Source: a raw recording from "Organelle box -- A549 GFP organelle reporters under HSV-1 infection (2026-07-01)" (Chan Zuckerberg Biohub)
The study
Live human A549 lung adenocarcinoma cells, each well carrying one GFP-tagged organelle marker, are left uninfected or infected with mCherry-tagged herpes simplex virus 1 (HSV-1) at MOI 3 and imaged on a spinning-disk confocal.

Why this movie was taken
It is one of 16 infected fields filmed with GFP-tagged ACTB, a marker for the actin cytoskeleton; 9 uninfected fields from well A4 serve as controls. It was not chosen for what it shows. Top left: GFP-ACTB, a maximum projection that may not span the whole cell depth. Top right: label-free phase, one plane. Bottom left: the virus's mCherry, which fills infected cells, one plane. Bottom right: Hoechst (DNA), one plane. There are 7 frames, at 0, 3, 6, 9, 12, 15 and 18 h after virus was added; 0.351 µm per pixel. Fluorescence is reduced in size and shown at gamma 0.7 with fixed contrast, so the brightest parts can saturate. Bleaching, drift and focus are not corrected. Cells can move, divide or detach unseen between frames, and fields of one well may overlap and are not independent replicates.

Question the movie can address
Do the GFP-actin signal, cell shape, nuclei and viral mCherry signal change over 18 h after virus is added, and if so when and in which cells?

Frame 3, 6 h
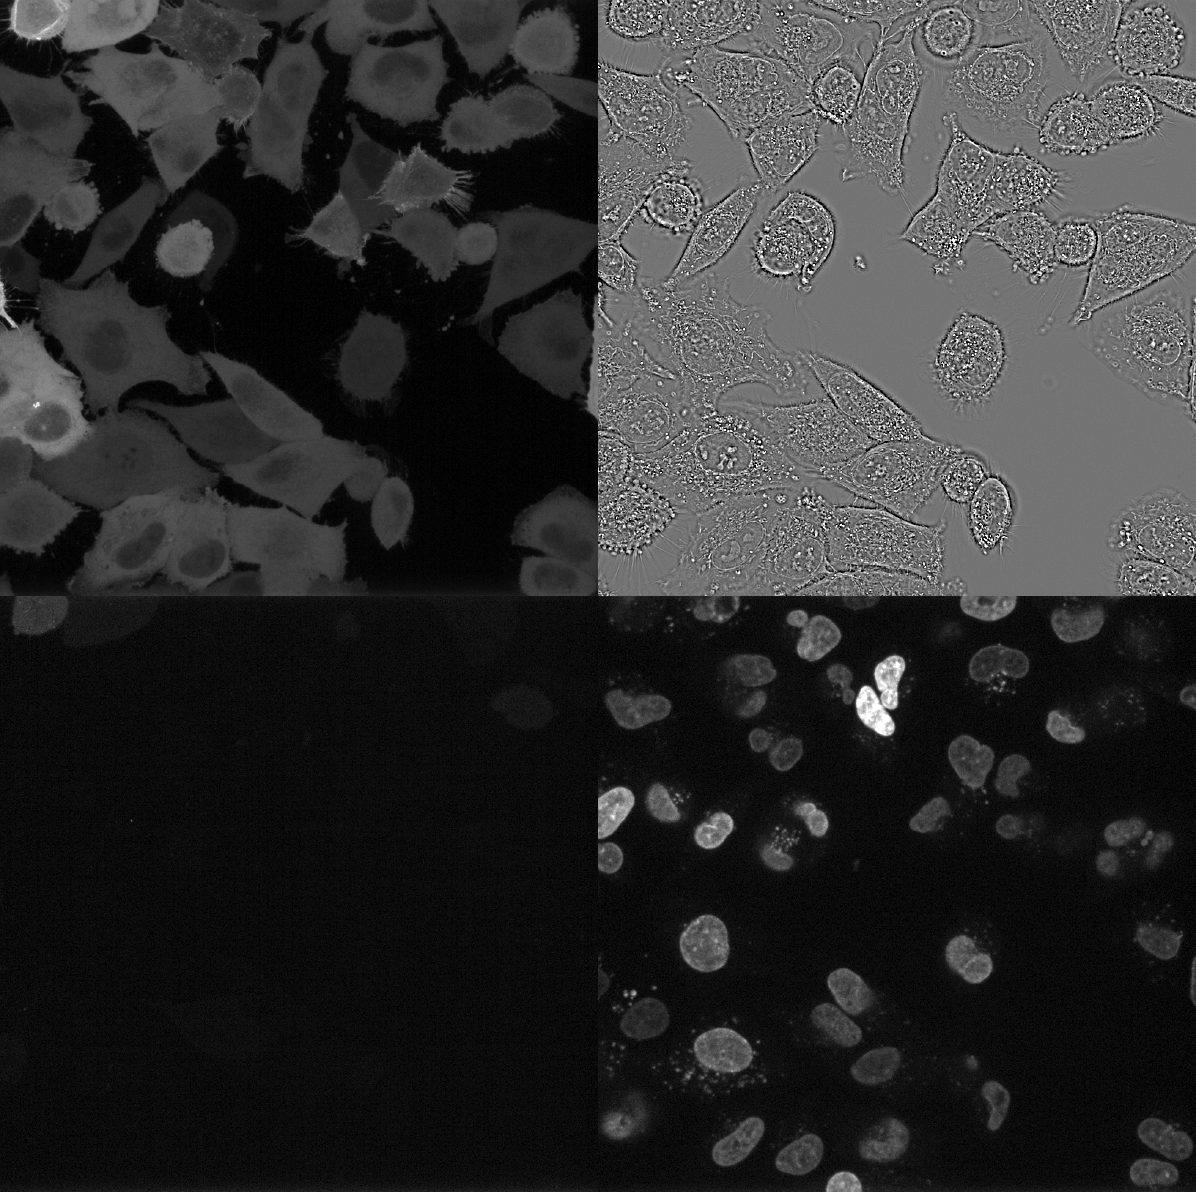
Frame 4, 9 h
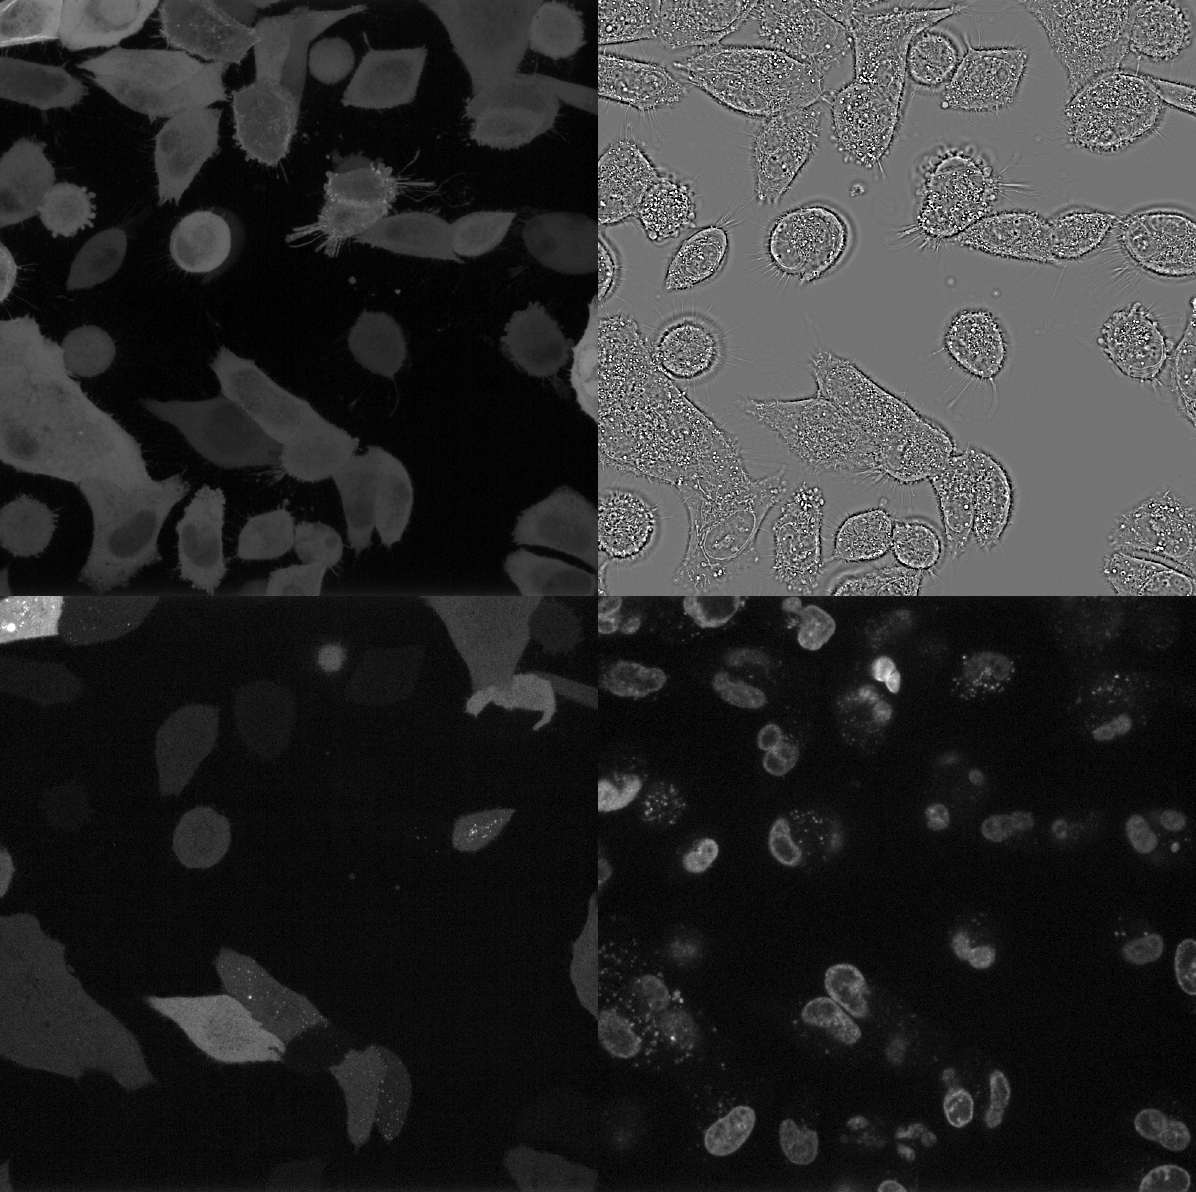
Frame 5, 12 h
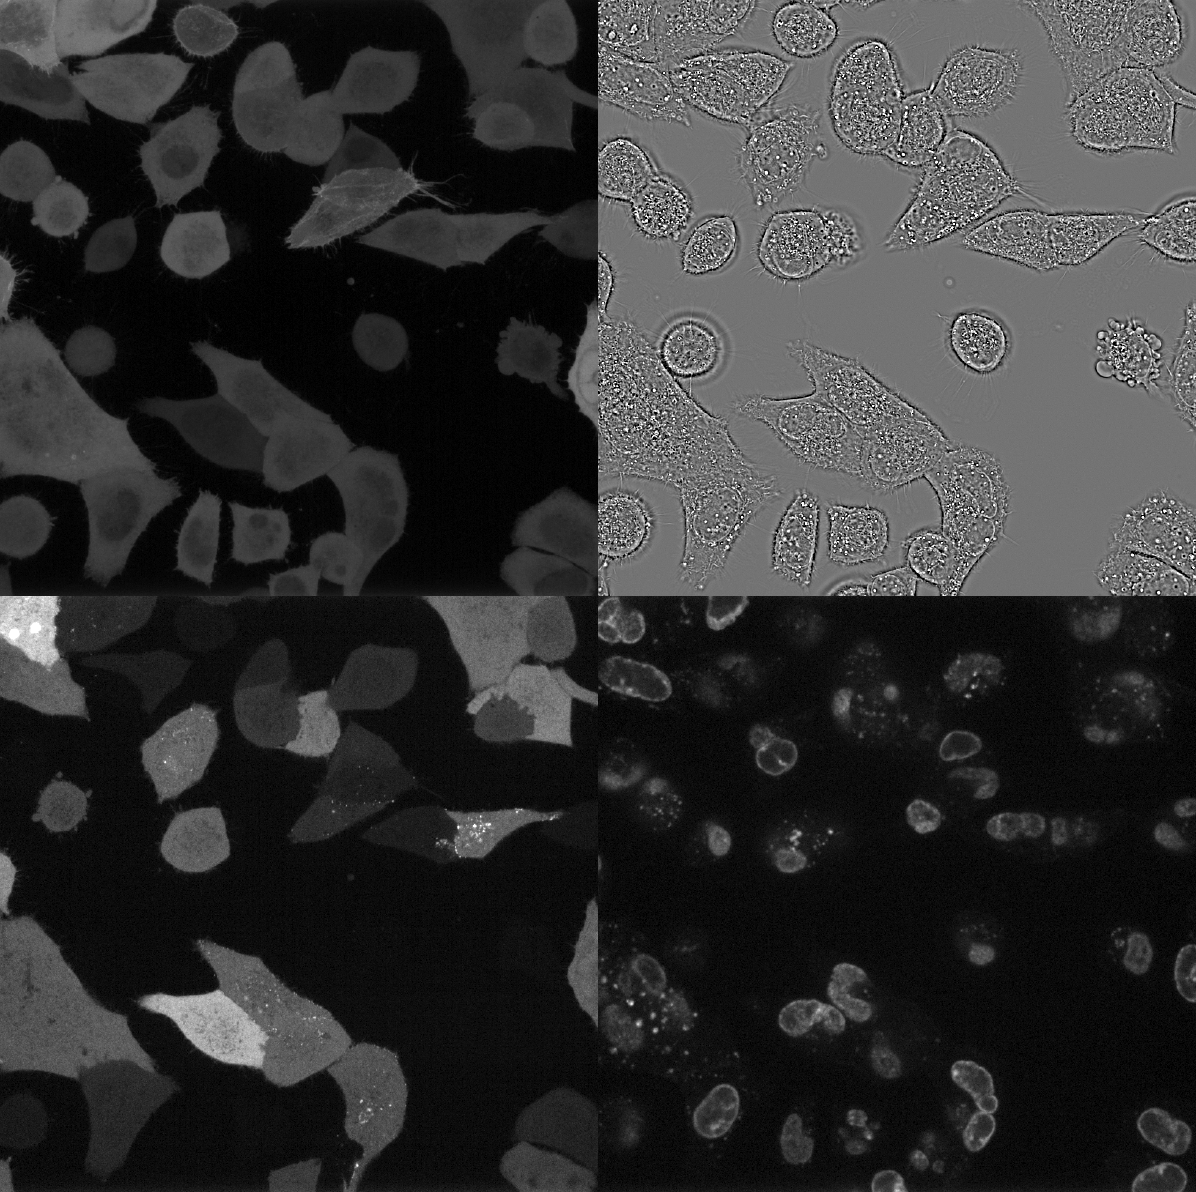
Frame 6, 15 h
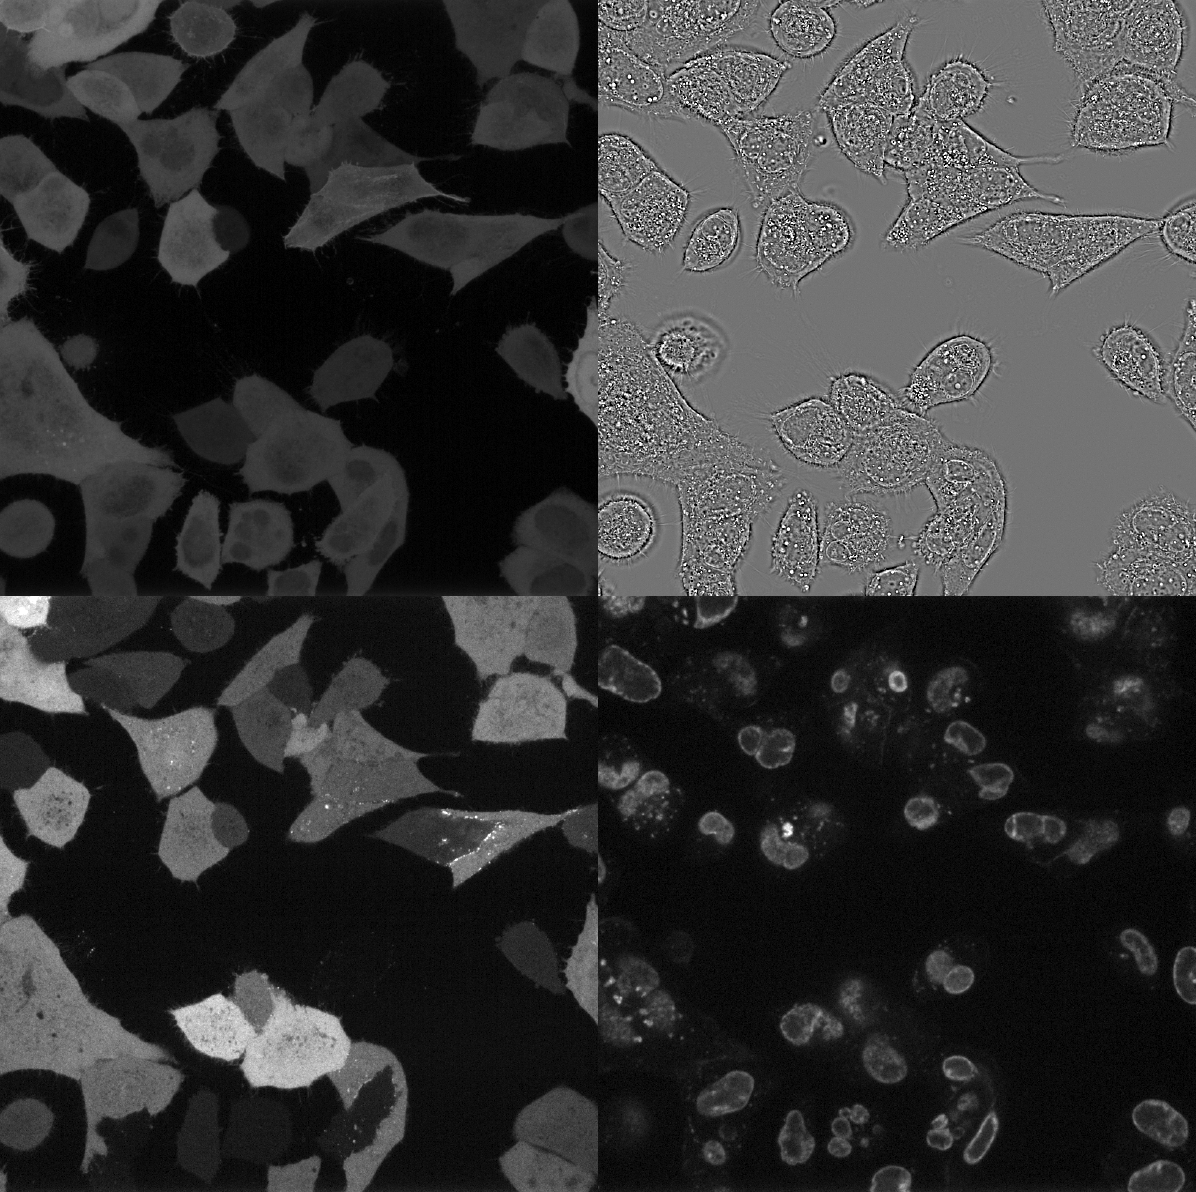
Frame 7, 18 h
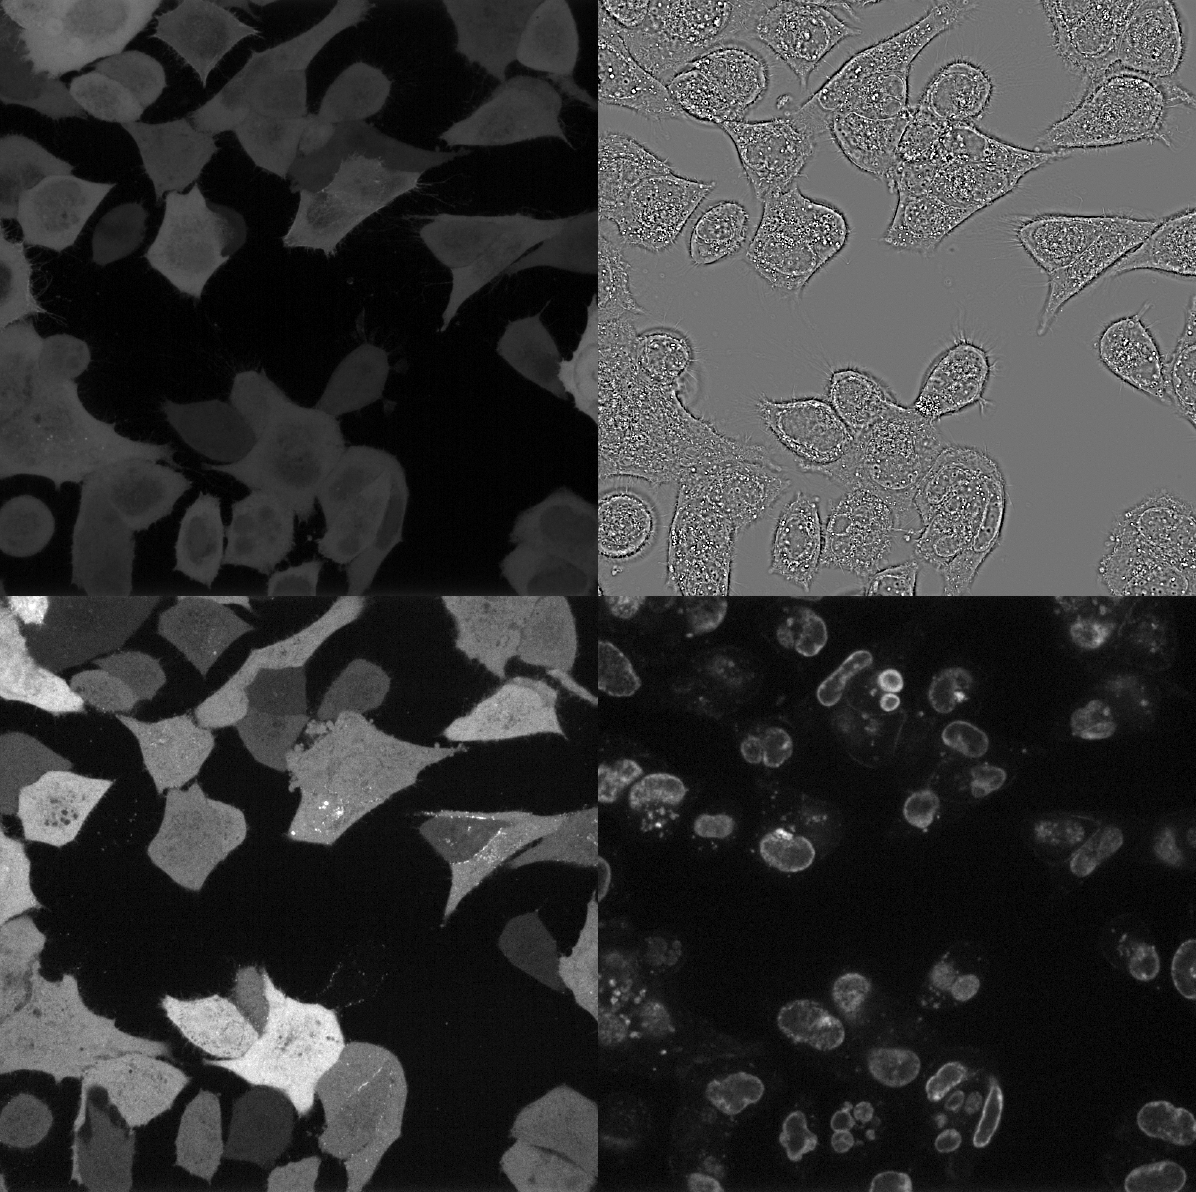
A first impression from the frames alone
Cells with almost no cytoplasmic mCherry carry mCherry puncta on or around their outlines. Seen: two compact oval cells stay near background in cytoplasmic mCherry to 18 h, when most cells are bright; discrete mCherry puncta outline one and dot the other. Fine puncta also lie near the ragged mCherry-poor cell above the left-edge body at 15 h. Known: at MOI 3 a few cells should receive no infectious particle, and released HSV-1 can bind neighbouring cells. Inference: these cells may be uninfected, abortively infected or restricting infection while collecting virions or mCherry-loaded vesicles from neighbours. Their compact shape without expression suggests rounding does not need detectable late reporter expression. The puncta could instead be endocytosed debris, or fluorescent material on retraction fibres and the substrate.

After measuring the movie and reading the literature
Red specks on cells still lacking virus signal
Eighteen hours into a herpes infection, all seven cell areas that had not yet lit up with the virus's red protein carried at least one tiny red speck, far more than bare dish or uninfected cells, but whether the specks came from neighbours or from the cell itself is not shown.

What is untested comes first: nothing here shows where the red specks come from, whether they sit outside or inside the cell, or whether the dark cells are infected.

What is seen: in four fields of one infected well, the few A549 cells still dark in viral mCherry carry small bright mCherry spots late in infection. At 18 h, 7 of 7 strictly dark regions have at least one and 4 of 7 have four or more; at 15 h, 8 of 13 and 3 of 13. Discs of similar area hold at least one spot in 0.8% of placements on uninfected cells and 11.9% on bare substrate. Density on dark cells climbs from 1.0 to 21.4 per 1000 µm² between 9 and 18 h, against 0.06 to 0.73 on substrate and 0.04 to 0.09 on uninfected cells, and the late contrast holds at four thresholds and at matched distance from bright cells. The 18 h figure rests on 28 spots.

The two named oval cells are confirmed: one is outlined at 15 and 18 h and clean at 6 and 9 h, the other is dotted. The ragged cell is weak because a bright neighbour's processes lie there. Outlining is not general: 3 of 7 regions show it, and pooled edge excess is borderline (17 of 28 against 41% of area, p=0.053) and absent at 9-12 h.

I favour particles shed by bright neighbours sticking to late dark cells, at about 50%. Timing, sparse substrate and small spot size fit. The strongest counter-evidence is that early spots are mostly interior (27 of 32 at 9 h) and that in the examples inspected diffuse mCherry fills the same place one frame later. The cell's own first product, or uptake, explains those equally well, so this rival stands at about 30%. The outlined cell's own diffuse signal also creeps up to about 2% of a typical infected cell. The spots could not arise from projection, as mCherry is one plane, but that plane may under-sample substrate and the GFP mask that defines the edge is projected.

Resistance is not supported. Spotted and unspotted dark regions at 15 h gained signal by 18 h at similar rates (3 of 8, 2 of 5), and dark area at 18 h, 2.7-4.1%, is near the 5% expected by chance at MOI 3. Rounding before reporter expression is true of the whole infected well.

No paper accompanies the record. The nearest result opened, PMC6997773, already shows labelled HSV-1 structures reaching a reporter-negative neighbour that then turns on; PMC5923088 shows vesicles on naive membranes. What remains new is the count in A549 cells. A z-stack, an ICP4 and capsid stain, and filming to 30 h would decide.

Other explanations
1. The cell's own first reporter product, or its endosomes filling, as puncta before diffuse fill (about 30%). For: early spots are mostly interior (27 of 32 at 9 h, 19 of 29 at 12 h) and followed by diffuse signal in the examples inspected. Against: a dotted outline with almost no diffuse signal is unexpected from a protein that fills cells. A mixture with the best explanation is plausible: late outlined spots may differ from early interior ones.
2. Processes, retraction fibres or fragments of bright neighbours on or under the dark cell (about 13%). For: likely for the ragged cell; substrate spots carry excess GFP (p about 3e-8). Against: C is outlined on all sides, spots 3-30 µm from bright cells. The missing GFP excess on dark cells is weak evidence because those cells are GFP-filled.
3. Endocytosed debris or lysosomes as sole cause (about 5%). mCherry spots near extranuclear Hoechst spots: 1 of 4 (main, 18 h), 0 of 5 (field_B_4_13, 18 h), 4 of 21 (field_B_4_7, 12 h, chance 0.14): no excess, small n.
4. Hot pixels, autofluorescence or display gain (about 2%): uninfected fields and persistence test argue against.
Raw-data handling: mCherry is one plane, so projection did not make the spots; no averaging over time was used. But the GFP mask is a projection, so 'edge' can be misplaced against the red plane; one plane may miss spots on the flat substrate and so inflate the cell/substrate ratio; size reduction limits spot size; 3 h sampling hides movement.

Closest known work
Nearest: PMC6997773 (opened as passages). Same: live imaging of GFP-capsid and MAL structures reaching a GFP-negative neighbour, which then turns on. Different: oligodendroglial cells, capsid tag, delivery along processes. Left as new here: only A549 cells, a cell-filling reporter, and a count of spots on dark cells against substrate and uninfected cells.
PMC5923088 (opened as passages): microvesicles from infected cells attach to the membrane of naive cells and are taken up; isolated vesicles, EM and dye.
PMC11406995 (opened as passages): exocytosed HSV-1 particles stay on the surface of the producing cell, not a bystander.
PMC6570482 (opened as passages): at MOI 2 about half of fibroblasts are ICP4-negative at 5 h, argued to be mostly abortive; no particle decoration in passages read.
PMC4810564 (opened as passages): superinfection exclusion; nothing on puncta in passages read.
PMC10456791 (opened as passages): HSV-1 transmission by nanotubes.
PMC10883806 (abstract only): particles exit singly.

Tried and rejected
Hot-pixel persistence: rejected. Hoechst co-localisation: no excess, small n. Edge enrichment as a general rule: borderline at 18 h, absent at 9-12 h. Fate: by position and appearance, 3 of 8 spotted and 2 of 5 unspotted dark regions at 15 h gained diffuse signal by 18 h; no difference, matching by eye, one of the unspotted is a degenerating fragment. Threshold choice: contrast survives four thresholds. Rounding without reporter: true but general; in the 4 infected fields cell area fell 19-41% between 3 and 6 h with 91-95% of it still dark, while it rose in 2 of 2 uninfected fields. An earlier statement that half the dark regions brighten was fixed-position only and is replaced.

